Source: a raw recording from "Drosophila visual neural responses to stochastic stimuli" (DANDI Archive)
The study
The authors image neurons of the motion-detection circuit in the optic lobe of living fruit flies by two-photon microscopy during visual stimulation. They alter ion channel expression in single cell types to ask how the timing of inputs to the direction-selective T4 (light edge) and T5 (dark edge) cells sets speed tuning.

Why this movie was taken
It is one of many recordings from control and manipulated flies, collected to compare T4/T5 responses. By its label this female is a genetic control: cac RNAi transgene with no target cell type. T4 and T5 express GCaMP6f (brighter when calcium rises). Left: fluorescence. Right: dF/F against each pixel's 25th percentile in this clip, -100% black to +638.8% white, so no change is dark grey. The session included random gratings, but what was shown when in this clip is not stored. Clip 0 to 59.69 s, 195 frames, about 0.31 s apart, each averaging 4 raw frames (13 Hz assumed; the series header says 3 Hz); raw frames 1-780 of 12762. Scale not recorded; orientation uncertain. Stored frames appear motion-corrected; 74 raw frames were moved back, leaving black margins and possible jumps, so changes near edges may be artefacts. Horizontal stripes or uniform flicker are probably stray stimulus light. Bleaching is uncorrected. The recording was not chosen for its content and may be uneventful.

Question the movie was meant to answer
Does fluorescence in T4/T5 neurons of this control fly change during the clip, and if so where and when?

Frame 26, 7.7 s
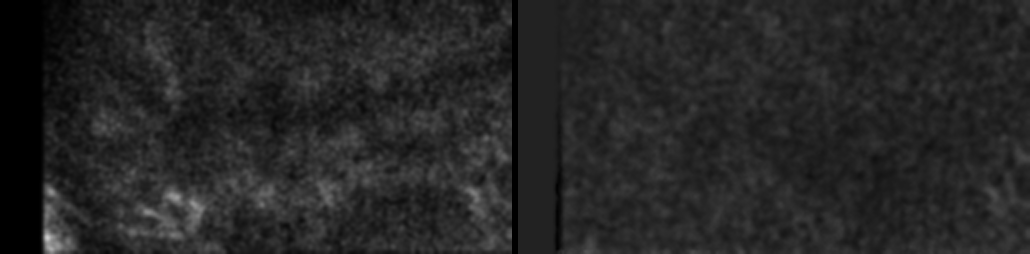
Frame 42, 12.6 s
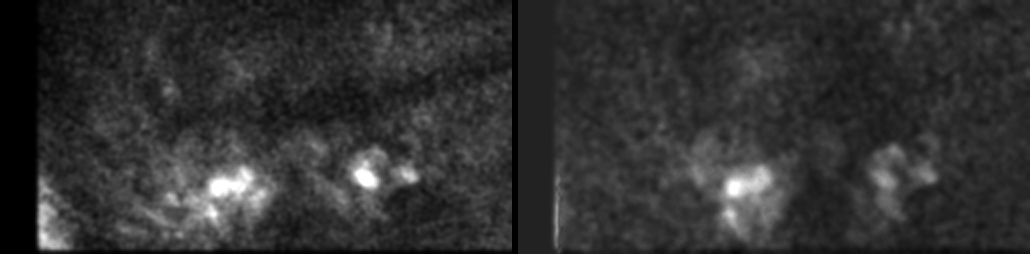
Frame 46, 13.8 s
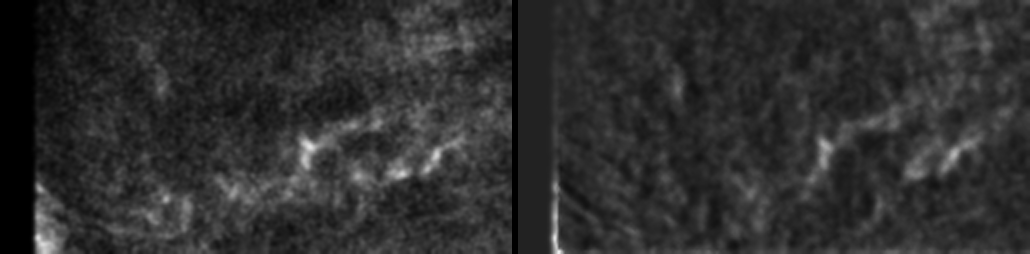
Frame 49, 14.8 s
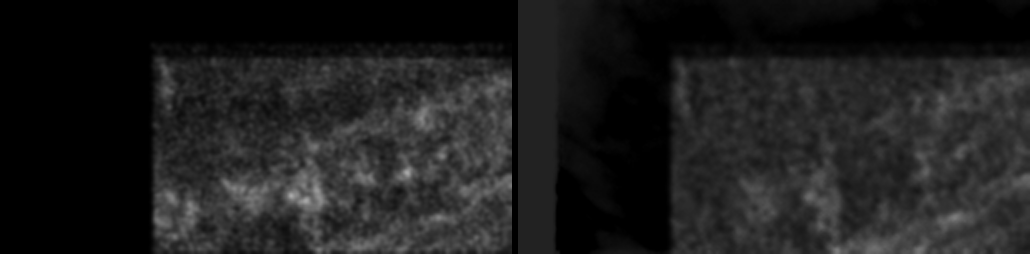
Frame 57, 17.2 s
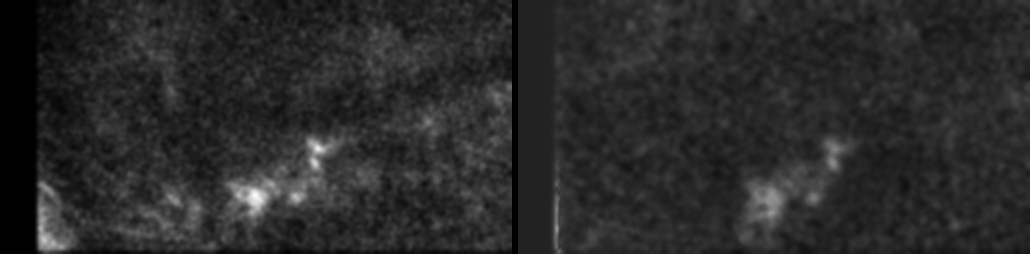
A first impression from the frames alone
Quiet gaps about 12 s apart divide the clip into four active epochs, two inward then two outward. Seen: the neuropil is near baseline at about 7-8, 21, 32, 43-44 and 56.5 s, at spacings of roughly 11-13.5 s. Each of the four active epochs between them holds one fast run early on (inward, inward, outward, outward). The 9-11 s pattern returns after about 48 s, which is four such epochs. Inference: the fly is seeing a roughly 12 s trial within a 48 s cycle, for example two directions by two polarities or speeds. The notes do not draw this out. It makes a sharp prediction: the next inward run should begin near 60 s, just after the clip ends. The gap at 21 s is the least complete.

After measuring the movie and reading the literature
Same timed sweep responses in six flies
In all six flies examined, waves of activity in motion-detecting neurons ran at the same moments, twice one way and then twice the other, so the flies were probably shown the same scripted moving pattern, and in four of the six the activity then began again as it had 48.6 seconds earlier.

What could not be tested comes first. The run predicted near 60 s lies after the clip, the stimulus log is not stored, and the source paper could not be opened. The 48 s cycle therefore rests on about 3 s of overlap.

T4 and T5 neurons carry a map of visual space, so a pattern crossing the screen should appear as a travelling patch of calcium. This control fly shows that. Activity has lows near 6.5, 21, 32, 43 and 56 s; the one at 21 s is barely quiet. Latency rises with image x in the runs of epochs 1 and 2 and falls in epochs 3 and 4 (+0.78, +0.74, -0.49, -0.40). In this movie alone only two of six pairwise latency comparisons pass the shift null.

The other flies make the case. Active periods coincide in six of six flies (mean r 0.73; highest null 0.40), and the run order is same, same, reverse, reverse in six of six. All 36 pair signs fit, with mean signed correlation 0.71; random window placements reached at most 0.58. A rhythm of one fly, or motion artefacts that differ between movies, would not do this; frame averaging or excerpting would not either. A shared stimulus script would.

Two parts of the first reading need narrowing. Epoch 1 contains an earlier event, about 8.5-11 s, that does not follow the order of its run, and this event, not the run, is what returns at the end. The return at 48.6 s ranks first of 156 lags in four of six flies, but 26th and 145th in the other two. Those two moved, yet a passing movie moved as well, so motion is only a possible excuse.

What distinguishes the paired runs is inferred. The dim floor of fluorescence is clearly higher after epochs 1 and 3 than after 2 and 4 in four of six flies, and weakly in the main movie. A light edge leaving the screen bright and a dark edge leaving it dark would fit, but only one of six shows the uniform offset expected from stray light. Bars or grating windows remain possible. The uneven onsets could reflect evenly clocked sweeps reaching the imaged visual field early from one side and late from the other; this was not tested.

The nearest paper opened, PMC8769539, sweeps dark and bright edges across the full screen in four directions to identify T4 and T5 terminals. A stimulus of this kind is ordinary. What remains is a partial timetable of the unstored script, useful for aligning these six clips, and no new biology.

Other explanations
1. Spontaneous or behavioural-state rhythm: against it, six subjects are locked to the same clip time, best lag 0 or +-0.31 s. Likelihood 0.01.

2. Motion or registration artefact: shifted frames differ between movies, and 15982823 had none moved yet shows the pattern clearly. Likelihood 0.01. Motion may explain the failed 48.6 s match in 15982946 and 15983436 (213 and 46 raw frames moved), but 15983084 had 71 moved and passed, so this is not established.

3. Stray light alone: cannot make local waves that cross tissue in reversed order. Likelihood 0.01.

4. Two speeds rather than two polarities within a pair: the matches look like unit-slope diagonals (a check matrix, by eye, not fitted), so speeds seem alike. Likelihood 0.05.

5. Bars or grating windows rather than edges: not excluded; 0.2.

6. A longer cycle whose fifth epoch only starts like the first: not excluded, since about 3 s overlap; 0.2.

7. More than one sweep per 12 s trial, for example another axis or another part of the screen, explaining the early event in epoch 1: not excluded, 0.4. It is compatible with the shared-script explanation.

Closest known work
PMC8769539 (opened by passages) is nearest: female flies, GCaMP6f in T4/T5 axon terminals; full-contrast dark or bright edges cross the full screen at 20 deg/s in four or eight directions, the four-direction set being used to identify T4 and T5 terminals; says T4/T5 are retinotopically organized. Differs: not this dataset, pseudo-random order, no schedule recovered from the recording. What is left as new: only the timing of the unstored script in these clips.

PMC5737883 (opened by passages): T4/T5 dendrite GCaMP6m imaging, with sweeping gratings before the protocol to assess responsiveness. Same practice, different stimulus.

PMC5582866 (abstract only): T4 ON, T5 OFF, four directional subtypes each. PMC5047565 (abstract only): T4/T5 terminals and a topographic lobula plate map.

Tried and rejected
MEASUREMENTS AGAINST OR NOT FOR THE READING:
- 48.6 s lag ranks 145 of 156 in 15982946 (r=-0.20) and 26 of 156 in 15983436 (r=0.20).
- The early event of epoch 1 is not part of the run, and its latency-x sign varies between flies (-0.39 to +0.35). Epoch 5 often runs in epoch 3's order (positive in 5 of 6, -0.76 in 15982946; forward score in 4 of 6).
- E1-E2 was equivocal by diagonal scoring in the main movie (0.16 against 0.14), and E2's best earlier lag there is 15.1 s with r=0.14, not 12 s.
- 4 of 6 latency-map pairs in the main movie miss p<0.05 by the map-shift null. At the strictest threshold 2 of 28 signs fail, both near zero.
- Lag-averaged frame correlation at 48 s is negative in 15982946 (-0.11) and small in 15983436 (0.06); 12, 24 and 36 s are weak throughout.
- The floor offset scales with or against baseline brightness in five movies; the main-movie alternation is weak.
- Gap-window controls gave mixed signs with some sizeable values (-0.46 to +0.53).

COULD PROCESSING MAKE IT? Four-frame averaging, the fixed 60 s excerpt and the dF/F baseline cannot reverse wave order or lock separate subjects. dF/F was recomputed from the fluorescence panel, excluding black margins. The excerpt does limit the 48 s claim to one partial repeat. Lags carry a 0.31 s step and depend on the assumed 13 Hz.

